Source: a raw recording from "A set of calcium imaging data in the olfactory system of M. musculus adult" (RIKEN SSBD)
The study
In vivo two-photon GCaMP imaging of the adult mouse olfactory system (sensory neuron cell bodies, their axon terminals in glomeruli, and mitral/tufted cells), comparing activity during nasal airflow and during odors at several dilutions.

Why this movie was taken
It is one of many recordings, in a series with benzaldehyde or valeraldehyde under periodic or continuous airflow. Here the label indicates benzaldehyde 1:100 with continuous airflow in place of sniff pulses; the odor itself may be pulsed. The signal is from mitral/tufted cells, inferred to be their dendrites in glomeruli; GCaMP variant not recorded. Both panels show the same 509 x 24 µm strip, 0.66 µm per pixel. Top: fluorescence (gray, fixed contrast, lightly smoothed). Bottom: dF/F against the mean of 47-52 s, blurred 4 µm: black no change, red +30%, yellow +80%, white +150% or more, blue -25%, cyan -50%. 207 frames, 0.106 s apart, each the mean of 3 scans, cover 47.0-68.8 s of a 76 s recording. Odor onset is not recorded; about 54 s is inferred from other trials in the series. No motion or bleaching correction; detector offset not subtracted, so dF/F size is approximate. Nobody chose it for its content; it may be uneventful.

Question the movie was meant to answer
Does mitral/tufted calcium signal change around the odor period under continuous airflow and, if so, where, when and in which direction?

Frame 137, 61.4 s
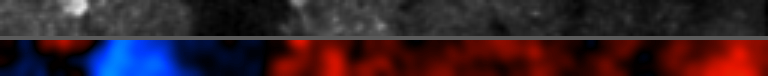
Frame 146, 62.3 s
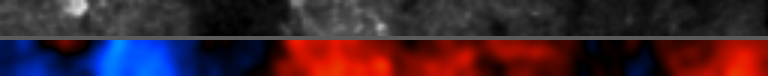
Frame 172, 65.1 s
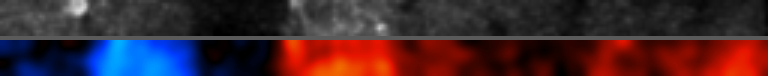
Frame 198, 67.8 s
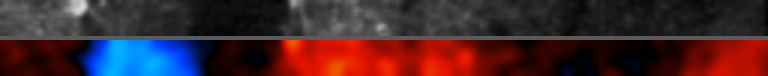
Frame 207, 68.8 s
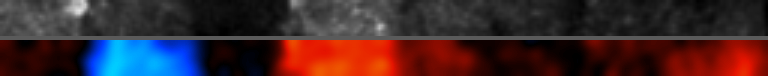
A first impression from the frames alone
Excitation returns after a complete collapse and builds in only one of two equally driven glomeruli. Seen: both glomeruli follow all ten pulses beyond or near the top of the scale. Tufts beside the gap empty to baseline by about 60.9-61.3 s, re-excite from 61.4 s and swell to about +40-50% over the next seconds with a sharp far border. The next glomerulus stays near +10-15%. Inference: the pause followed by growth is not simple slow calcium decay or monotonic odor washout. It could be inhibition masking residual receptor input and then fading, delayed sensory afterdischarge, or plateau depolarization of tufted cells. From the earlier notes, valeraldehyde leaves these tufts suppressed instead, so the effect depends on the odor.

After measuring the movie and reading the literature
Odor-driven glomerulus goes quiet, then re-excites for seconds
In both of two benzaldehyde trials in one mouse, one glomerulus followed ten odor pulses, fell back to baseline for about half a second, then climbed to a raised level until the movie ended about seven seconds later, while the next glomerulus kept only a small residue and did not regrow.

The cause cannot be tested here: there is no stimulus or airflow trace, no receptor-terminal imaging and no no-odor trial. What follows is a seen pattern in one glomerulus of one field, in 2 of 2 benzaldehyde trials, with an inferred mechanism.

Two adjacent glomeruli follow ten benzaldehyde pulses, the last peaking at 60.23 s. The one beside the dark gap (G1) then falls to its pre-odor level, stays there until about 61.3 s, and brightens again, passing a common threshold at 61.39 s in movie 65 and 61.50 s in movie 64. Most growth is over by about 64 s; the raised level, +26-43% on the colour scale, lasts to the end. The neighbour keeps a flat 10-18% on its left and decays on its right. A blind scan of the strip finds pause-then-regrowth in 5 of 21 driven bins (65) and 4 of 21 (64), all at G1, and in none of the four valeraldehyde movies, where G1 is instead suppressed by more than half.

The raw data handling could not have produced this. Drift is below a third of a pixel, no pixels clip in the after-period and none hit black in the dip, the 3-scan average is shorter than the dip, and three row bands agree. The excerpt ends at 68.8 s, so the end of the plateau is unknown.

Two parts of the claim need correction. Drive is equal in absolute brightness only for the near part of the neighbour; relative drive is larger there. And the far right end also stays raised after benzaldehyde, without a pause.

Return to baseline and renewed rise exclude slow calcium decay alone. The best reading is an after-response released as brief inhibition or desensitisation fades; inhibition was not measured, and the undershoot that would favour it appears in movie 64 but not in the mean of movie 65. Residual benzaldehyde is the main rival, supported by the other raised regions. A flow switch is possible, as the restart is nearly time-locked across trials, but the two valeraldehyde continuous trials show the opposite. A tufted plateau is unsupported.

Nearest opened paper: Adam 2014, with occasional mitral off-responses and none in tufted cells. Left as new is the glomerulus-wide pause and regrowth with odor-dependent sign. Patterson 2013 and the likely source, Iwata 2017, could not be read. This is a clean, repeated case of a known kind.

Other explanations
1. Residual benzaldehyde in tubing or mucus as sole cause (about 0.27). For: RR keeps an unbroken plateau and G2a a flat residue after benzaldehyde; G1 may carry the more sensitive receptor. Against: G2 has the larger relative pulse response but the smaller residue, and lingering odor alone gives neither a gap to baseline nor regrowth. A hybrid, residual odor masked and then unmasked, is not excluded and counts under the best explanation.

2. Airflow switch, pulsed flow ending and continuous flow resuming near 61.3 s (about 0.08). For: the restart time is nearly the same in both trials (+0.15 at 61.39 and 61.50 s) and step-like in 65; G1 follows airflow in periodic trials; no stimulus trace exists. Against: 2 of 2 valeraldehyde continuous trials show suppression, not a rise; no common step in other regions; the level exceeds the continuous-flow baseline.

3. Spontaneous upswing (under 0.02): pre-odor 2-s means stay within -0.07 to +0.11 against about +0.7 twice.

4. Drift, focus, bleaching, saturation, smoothing or display (about 0.01): shift 0.3 px or less; no clipped pixels in G1 or G2 from 0.4 s after the last peak and no black-floor pixels in the dip; the same in three row bands; the 3-scan mean spans 0.1 s against a dip of about 0.5 s.

5. Slow indicator decay as sole cause: excluded by the gap; it may shape the tail in G2b.

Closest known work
Nearest opened: PMC4219419 (Adam 2014), two-photon imaging in mouse bulb: mitral cells occasionally show off-responses, none found in almost 1000 tufted cell-odor pairs. Same: output-neuron excitation after odor. Left as new in this movie: pause then regrowth across one glomerulus' dendritic tuft after faithful pulse following, with the opposite after-sign for a second odor (one glomerulus, one animal).

PMC3578271 (opened): juxtaglomerular OFF cells, locked to odor offset; single cells, transient.

PMC8059884 (opened): glutamate onto M/T dendrites, patterns differing between glomeruli, including prolonged increases returning slowly after offset; no silence followed by regrowth in the passages read.

PMC8127944 (opened): extends the response window by 1 s because inhibition induces rebound in tufted cells (cites Cavarretta 2018, not opened).

PMC6397952 (opened): M/T spike responses to concentration decrements.

PMC3610170 (opened): M/T signals at odor offset in awake mice can come from sniff bursts.

PMC3761593 (Patterson 2013, odor 'afterimage'; a check, not in the open collection): possibly the closest; known only by title.

Matsumoto 2009, odor-induced persistent discharge of mitral cells: not opened, title seen in a check.

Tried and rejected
Rejected as causes of the G1 rise: drift, clipping and black floor, spontaneous upswing, bleed between glomeruli (the step in the profile at the G1 border), and a row-limited artefact. A common airflow step in all regions was sought and not seen.

Measurements against the reading, kept: mean undershoot absent in 65; RR and G2a also stay raised; relative drive unequal; restart nearly time-locked across trials, which an external switch would also give; growth largely over by about 64 s.

No coupling claim: post-odor fast correlation of G1 with G2b was -0.45 in 65 and +0.26 in 64. No bursting claim: fast SD in G1 .0144 to .0159 (65), .0159 to .0153 (64). The per-region 2 SD onset in 64 (61.8-62.0 s) is later than the common-threshold onset (61.50 s), because its baseline is noisier. A check failed and was redone in a check.

